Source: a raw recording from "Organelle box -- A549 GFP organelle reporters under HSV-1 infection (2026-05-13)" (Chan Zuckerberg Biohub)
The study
Live A549 human lung adenocarcinoma cells, each well carrying one of eight GFP organelle markers, are left uninfected or given mCherry-tagged herpes simplex virus 1 (HSV-1) at MOI 3 and imaged on a spinning-disk confocal.

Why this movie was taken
It is one of 16 infected fields (well B3) with the LAMP1 marker; 9 uninfected fields (well A3) are the control. The collection records organelles, cell shape, nuclei and virus signal together over time. Four panels show one field: top left, GFP-LAMP1 (lysosomes), a maximum projection that may not span the whole cell depth; top right, label-free phase, one plane; bottom left, viral mCherry, which fills infected cells, one plane; bottom right, Hoechst (DNA), one plane. There are 8 frames, at 0, 3, 6, 9, 12, 15, 18 and 21 h after virus was added; 0.352 µm per pixel. Fluorescence is shown with gamma 0.7 and fixed contrast; the brightest parts can saturate. Bleaching, drift and focus are uncorrected. Cells can move, divide or detach unseen between frames. Fields of one well may overlap and are not independent replicates. The field was not chosen for what it shows.

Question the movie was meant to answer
Do the LAMP1 signal, cell shape, nuclei and viral mCherry change over 21 h after virus is added, and if so when and in which cells?

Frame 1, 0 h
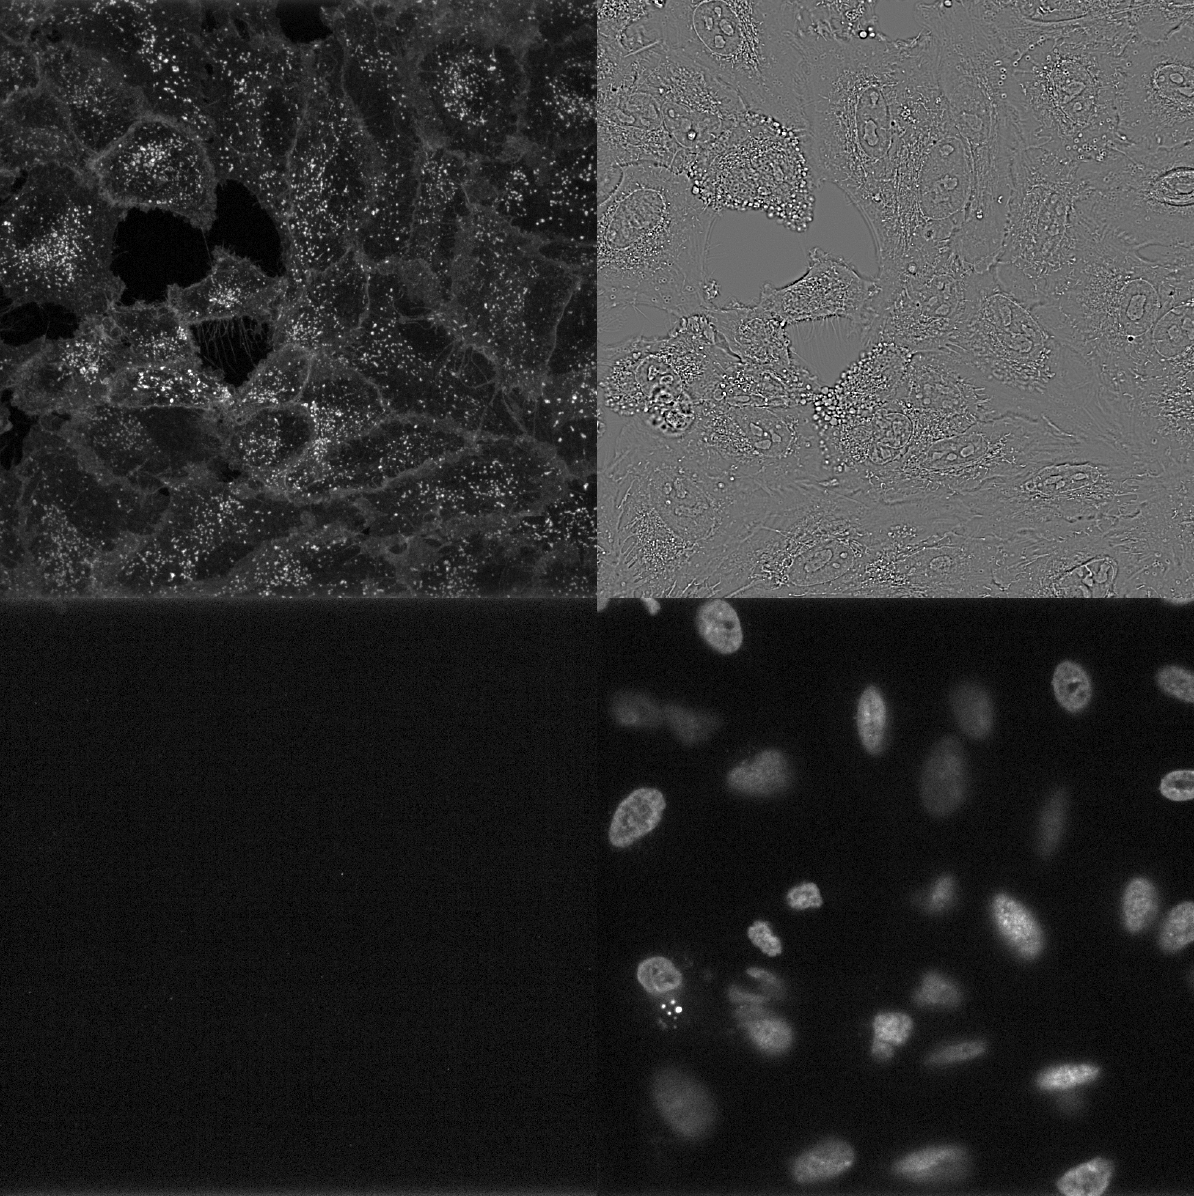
The A549 cells form a nearly confluent epithelial sheet that has so far shown no sign of viral gene expression: the viral mCherry panel is at background. LAMP1 is a heavily glycosylated membrane protein of late endosomes and lysosomes, the acidic compartments that degrade endocytosed and autophagic cargo. Here GFP-LAMP1 marks many separate puncta, gathered near the nucleus in some cells and scattered through the cytoplasm in others, as expected when motors carry lysosomes both ways along microtubules. Its fainter outline of cell borders shows that some of the protein also sits at the plasma membrane, and thin membrane fibres cross one gap in the sheet, probably retraction fibres or filopodia.

Most nuclei are oval, with mottled chromatin and dark nucleoli. Two small, lobed nuclei beside the gaps may belong to recent daughter cells. One cluster of compact, bright DNA fragments, near a vacuolated body in phase, suggests a cell already dying, too early to blame on this infection.

HSV-1 is known to deliver its DNA to the nucleus, replicate there and use host membranes for envelopment and exit. At MOI 3 most cells should receive virus, so the experiment asks when each cell turns mCherry-positive and whether its lysosomes, shape and nucleus change with it.

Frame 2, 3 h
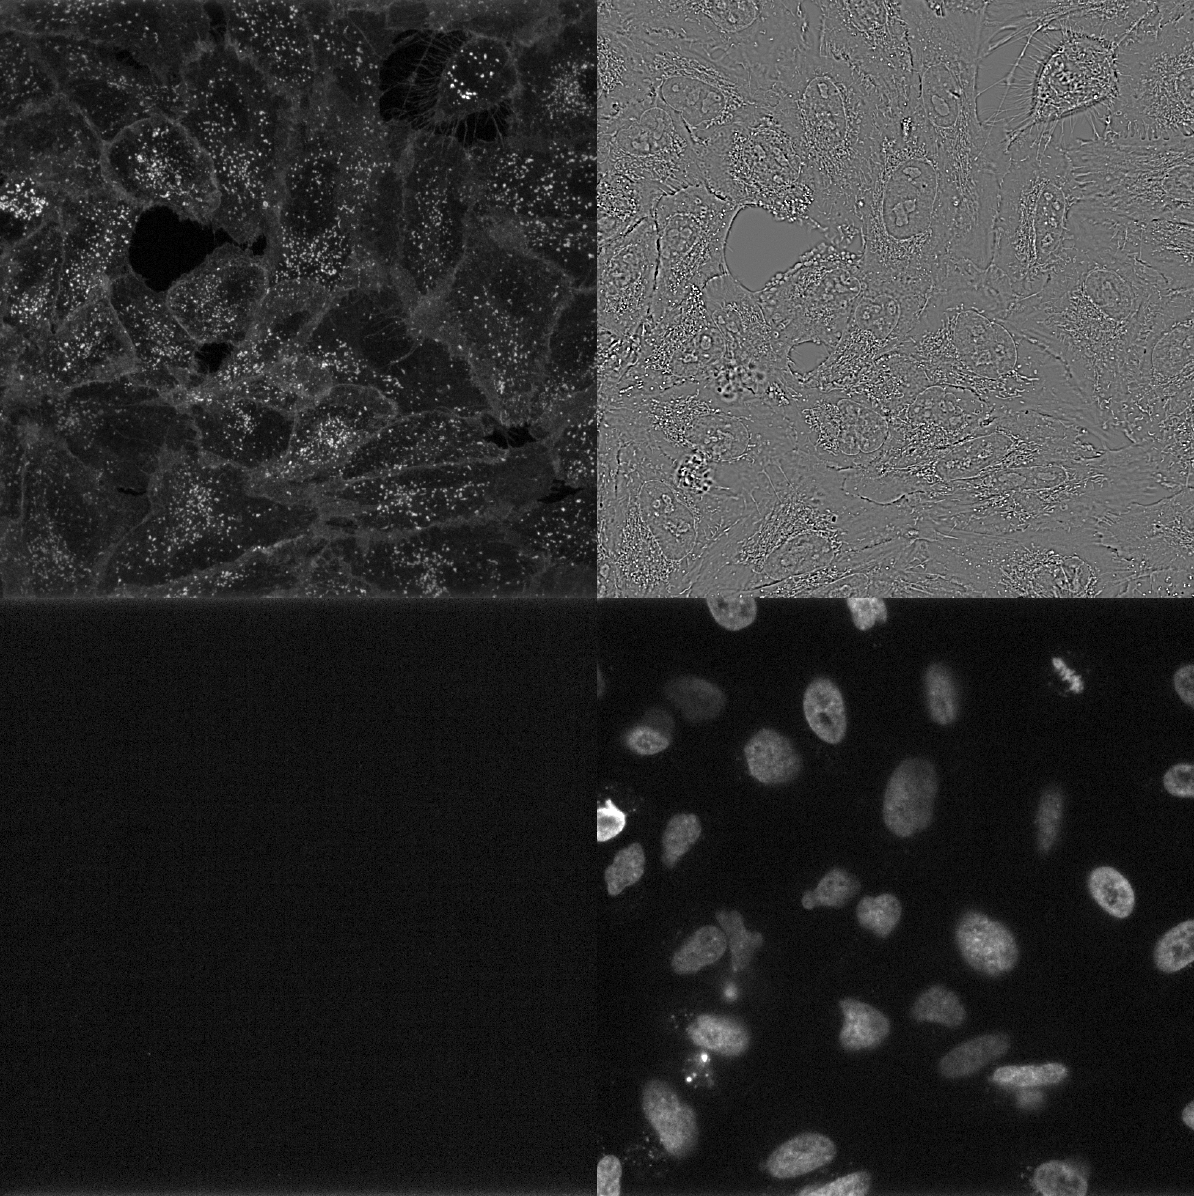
The sheet still behaves like growing, migrating epithelium, with viral mCherry at background in every cell. This means reporter protein is not yet detectable, not that virus has failed to enter. One cell has reached mitosis: its chromosomes are aligned in a metaphase plate, probably in the cell whose oval interphase nucleus sat there at 0 h. It has pulled its margins inward, leaving LAMP1-labelled retraction fibres attached across a newly opened space. Its lysosomes look brighter and more tightly grouped, probably because rounding stacks them in the projection. HSV-1 is known to block cell-cycle progression, so this cell was either uninfected or not yet arrested.

Neighbours have spread or crawled into most of the earlier gaps, leaving one large opening. The two small, lobed nuclei can no longer be matched with confidence. The bright DNA fragments persist, and a cell at the field edge now shows intensely bright, condensed DNA beside a dense LAMP1 cluster, possibly dying or mitotic. Elsewhere lysosomes remain punctate, with no consistent redistribution.

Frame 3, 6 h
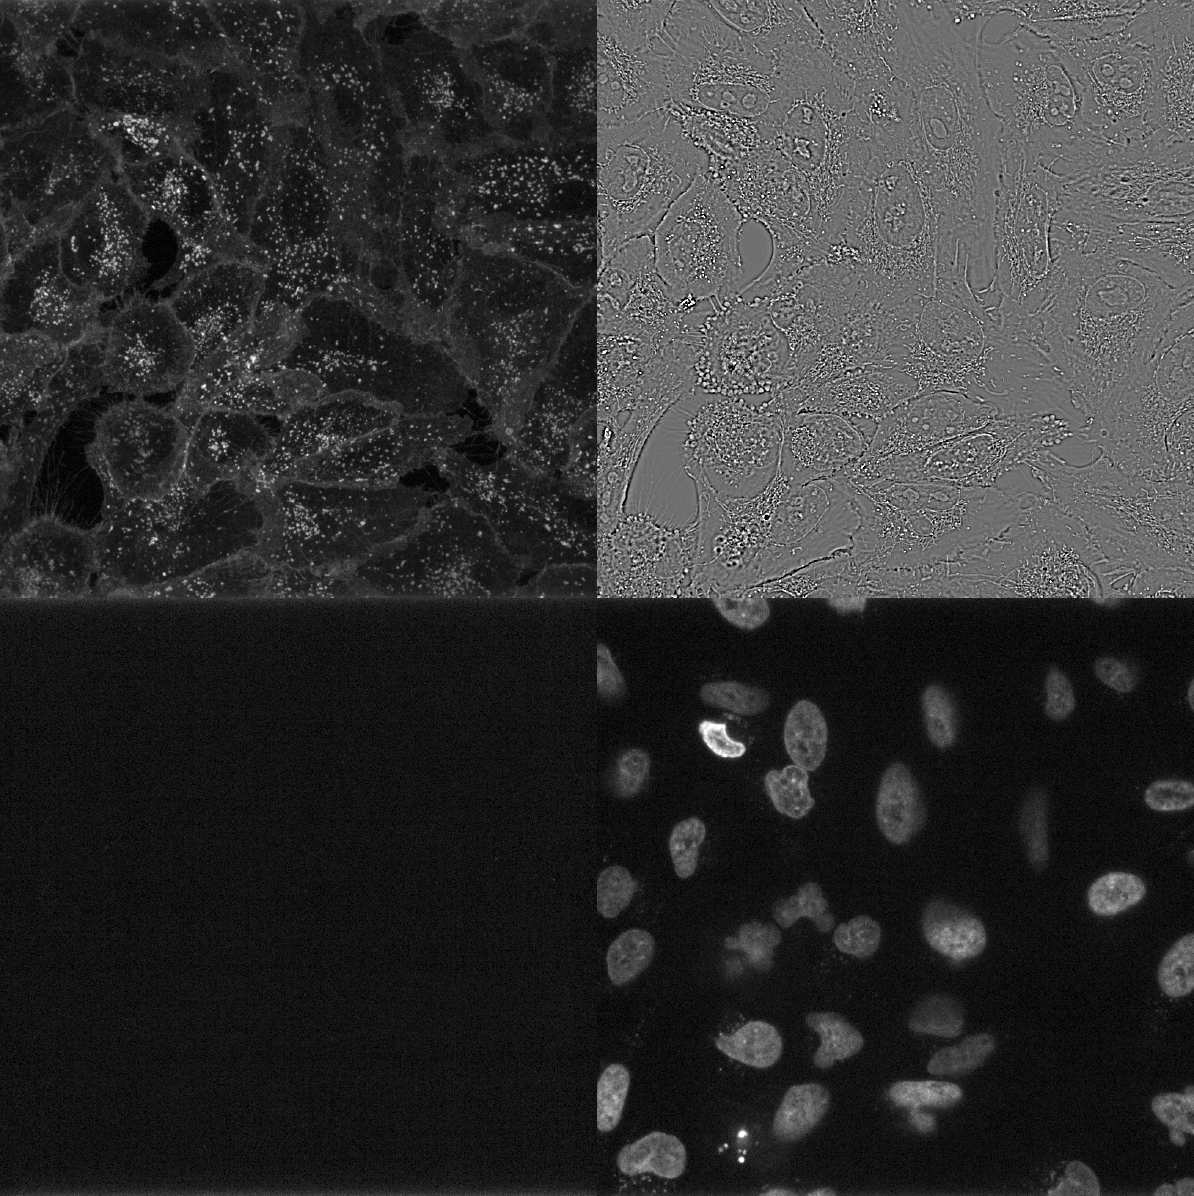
The dividing cell has probably finished mitosis. Two small interphase nuclei now lie near the former metaphase plate, in flattened cells that have closed much of the space its rounding opened. HSV-1 had therefore not blocked division in this cell, although infection could still be developing. Viral mCherry remains at background in every cell, even though HSV-1 gene expression is often well under way by 6 h in other systems. Entry may be slow or inefficient here, or the reporter too dim to detect.

Migration continues to remodel the sheet: the largest gap has shrunk, while another has opened between separating cells, bridged by LAMP1-labelled retraction fibres. Lysosomes remain punctate, without a shared redistribution. Lobed nuclei are again present, but similar ones predate any viral signal.

The intensely bright DNA last seen at the field edge probably belongs to the cell now inside the field. Its compact crescent nucleus, still beside densely packed lysosomes, favours dying over mitosis. The older DNA fragments have shifted with their vacuolated body, perhaps a corpse carried or engulfed by neighbours.

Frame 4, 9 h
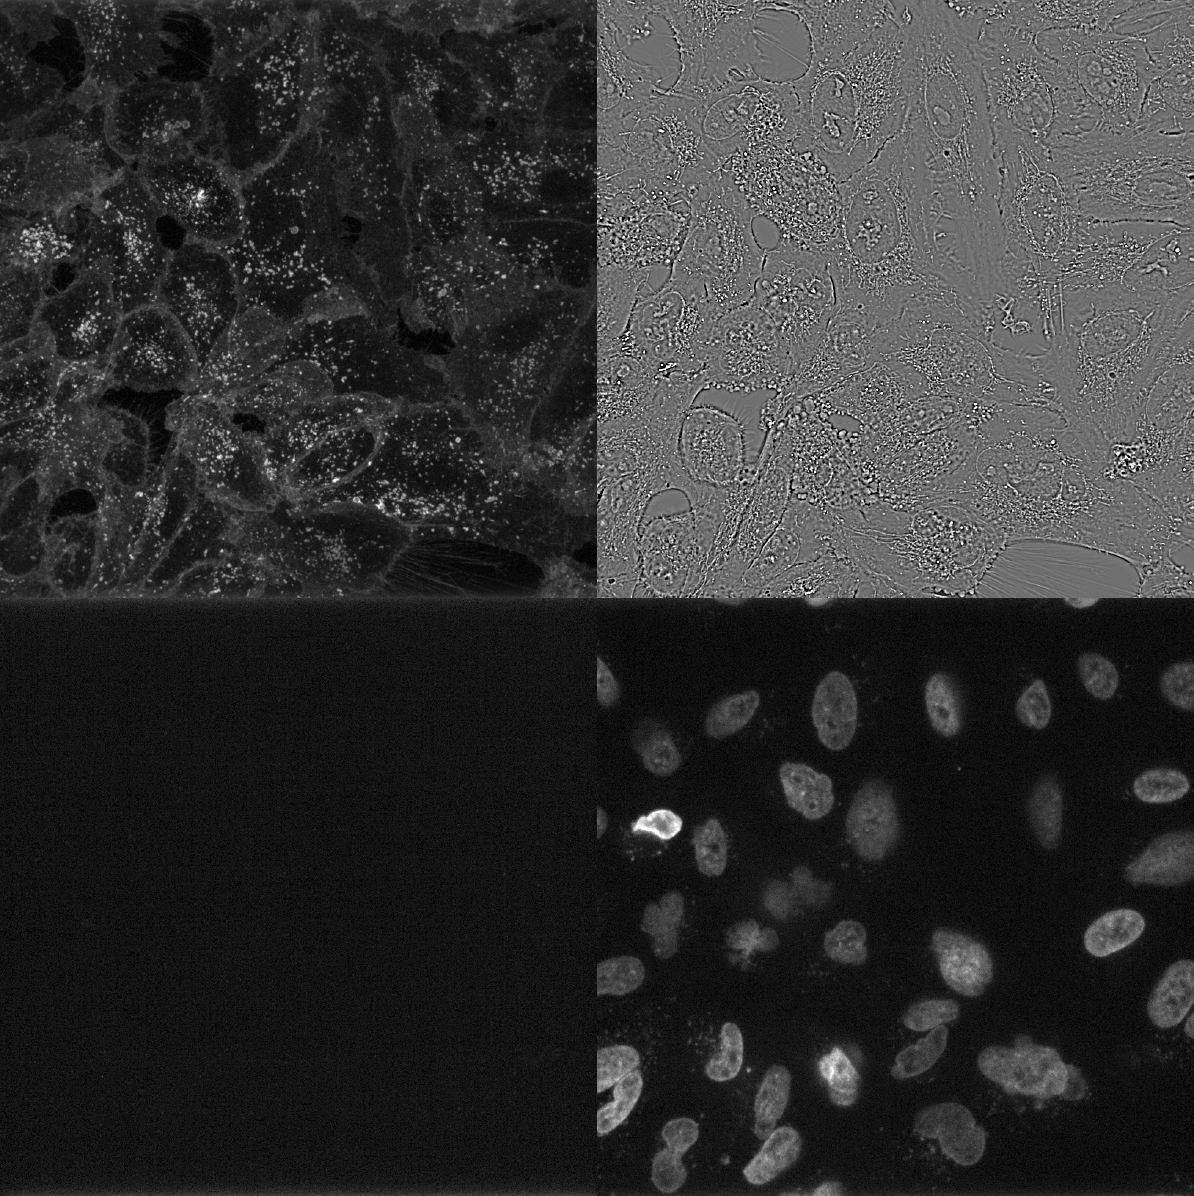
Viral mCherry is still not clearly above background in any cell, so 9 h brings no detectable reporter expression. Migration continues to dominate: cells have crowded into the former large opening and divided it into smaller spaces, while neighbours have pulled apart elsewhere and opened new gaps. LAMP1-labelled fibres cross the newest large gap, consistent with retracting margins that stay anchored. Gaps therefore open and close without a general loss of adhesion.

Several nuclei are lobed, one now deeply enough to look flower-like. Cytoskeletal squeezing, abnormal division or early infection could each do this, and without mCherry they cannot be separated. Lysosomes remain punctate, with no shared redistribution.

The cell with the intensely bright nucleus has probably moved back toward the field edge with its dense LAMP1 cluster. Its nucleus has changed from crescent to teardrop but has not fragmented, which weakens my earlier reading of dying; a compressed living cell or a carried corpse remains possible. The older DNA fragments are gone from this plane, through detachment, digestion or a focus change.

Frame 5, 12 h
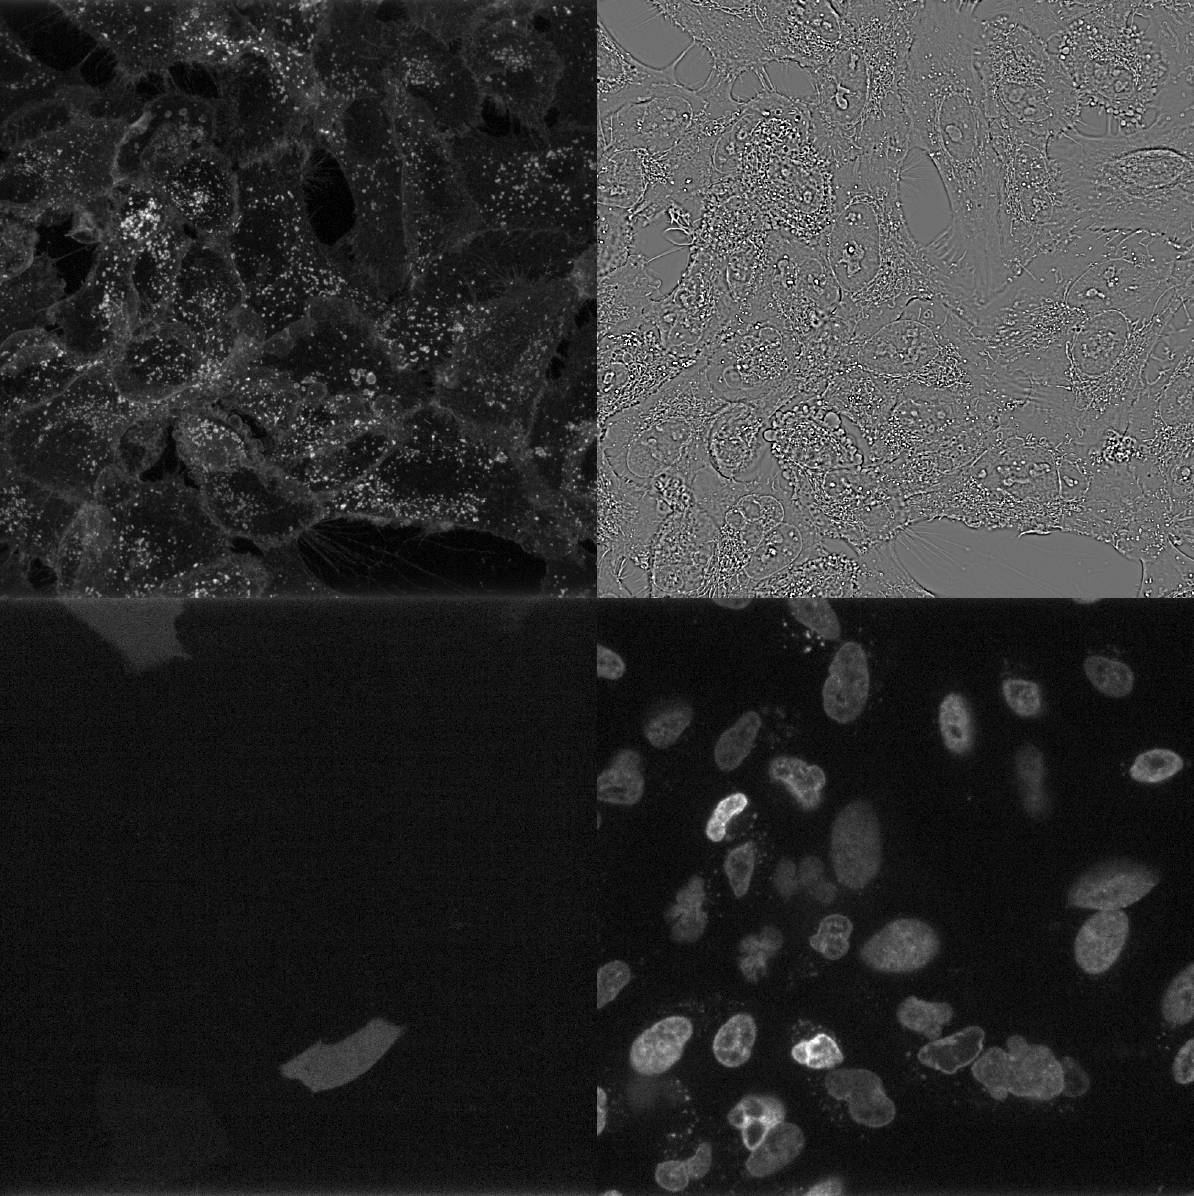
Viral reporter expression has begun, but in only a few cells. One cell beside the largest gap and another at the field edge are clearly mCherry-positive; a third cell, and a sliver of a fourth entering at the edge, are only just above background. The sheet is therefore switching on asynchronously, perhaps because genome uptake and silencing differ from cell to cell.

In the positive cell by the gap, chromatin has retreated into a thin rim around a dark interior. Its nucleus is probably the mottled, elongated one seen there at 9 h, so reporter and chromatin changed within the same 3 h. In other HSV-1 infections, growing viral replication compartments push host chromatin outward (PMC6832731), which fits here. The faint cell encloses two touching nuclei, one with large chromatin-free holes and one of ordinary mottled texture, so the holes may be an early stage in one nucleus or unrelated to infection. Most lobed nuclei still lack mCherry, so lobing alone does not mark infection.

Lysosomes around the positive cells remain punctate, without obvious clustering. Retraction now outpaces gap filling: bare area has roughly doubled since 9 h, to about 7% of the field. The intensely bright nucleus, now elongated and intact, still moves with its LAMP1 cluster, further favouring a living cell.

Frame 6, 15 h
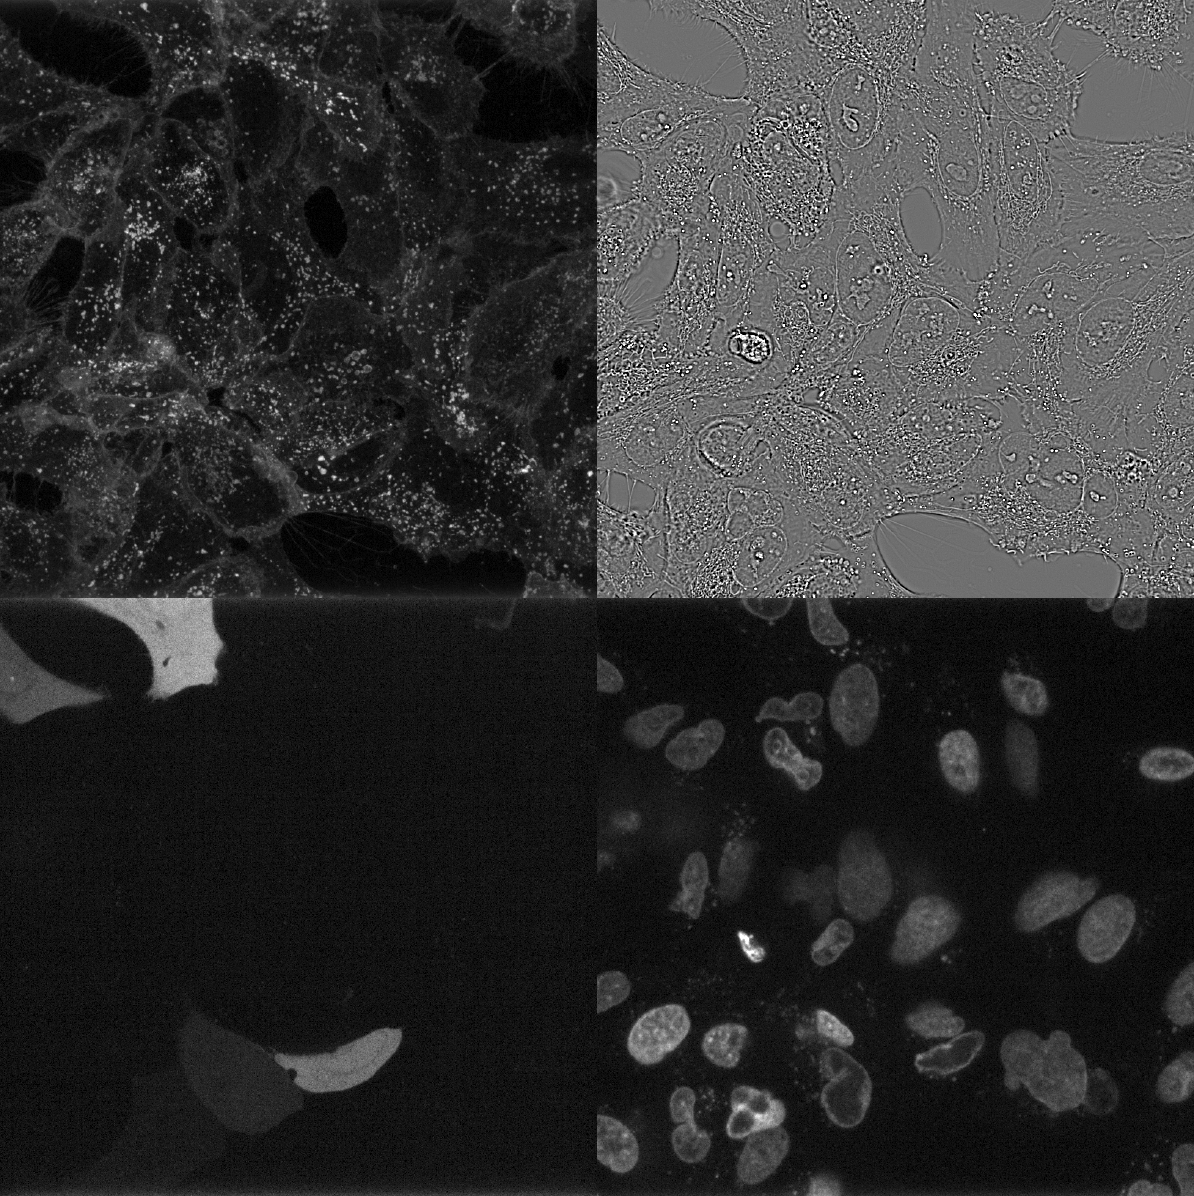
Viral expression is strengthening in cells already switched on and appearing in more of them, still in a minority. The edge and gap-side cells are brighter in mCherry, most strongly the edge cell. Two further cells are now clearly positive: one across a gap from the edge cell, and one touching the gap-side cell. Contact could mean spread, but 15 h of delayed first-round expression explains it equally well.

The gap-side cell's chromatin rim persists. Its newly positive neighbour, whose nucleus was still mottled at 12 h, now also has a darkened interior and bright margin, supporting the replication-compartment reading. The faint cell keeps one hollowed and one ordinary nucleus while its mCherry lags. Lysosomes remain punctate without a common rearrangement; the gap-side cell is LAMP1-poor, but was already so at 12 h. Gaps keep widening, to about 11% of the field, and many are lined by mCherry-negative cells.

A refractile, mCherry-negative body with compact DNA is probably a dying cell. It lies where a flower-like nucleus sat at 12 h and none is seen now, so that cell is the likeliest source. The blebbing cell beside the positives has probably survived, as an intact nucleus remains close to its place. The LAMP1 cluster has lost its bright nucleus, so my inference that it was alive is no longer secure.

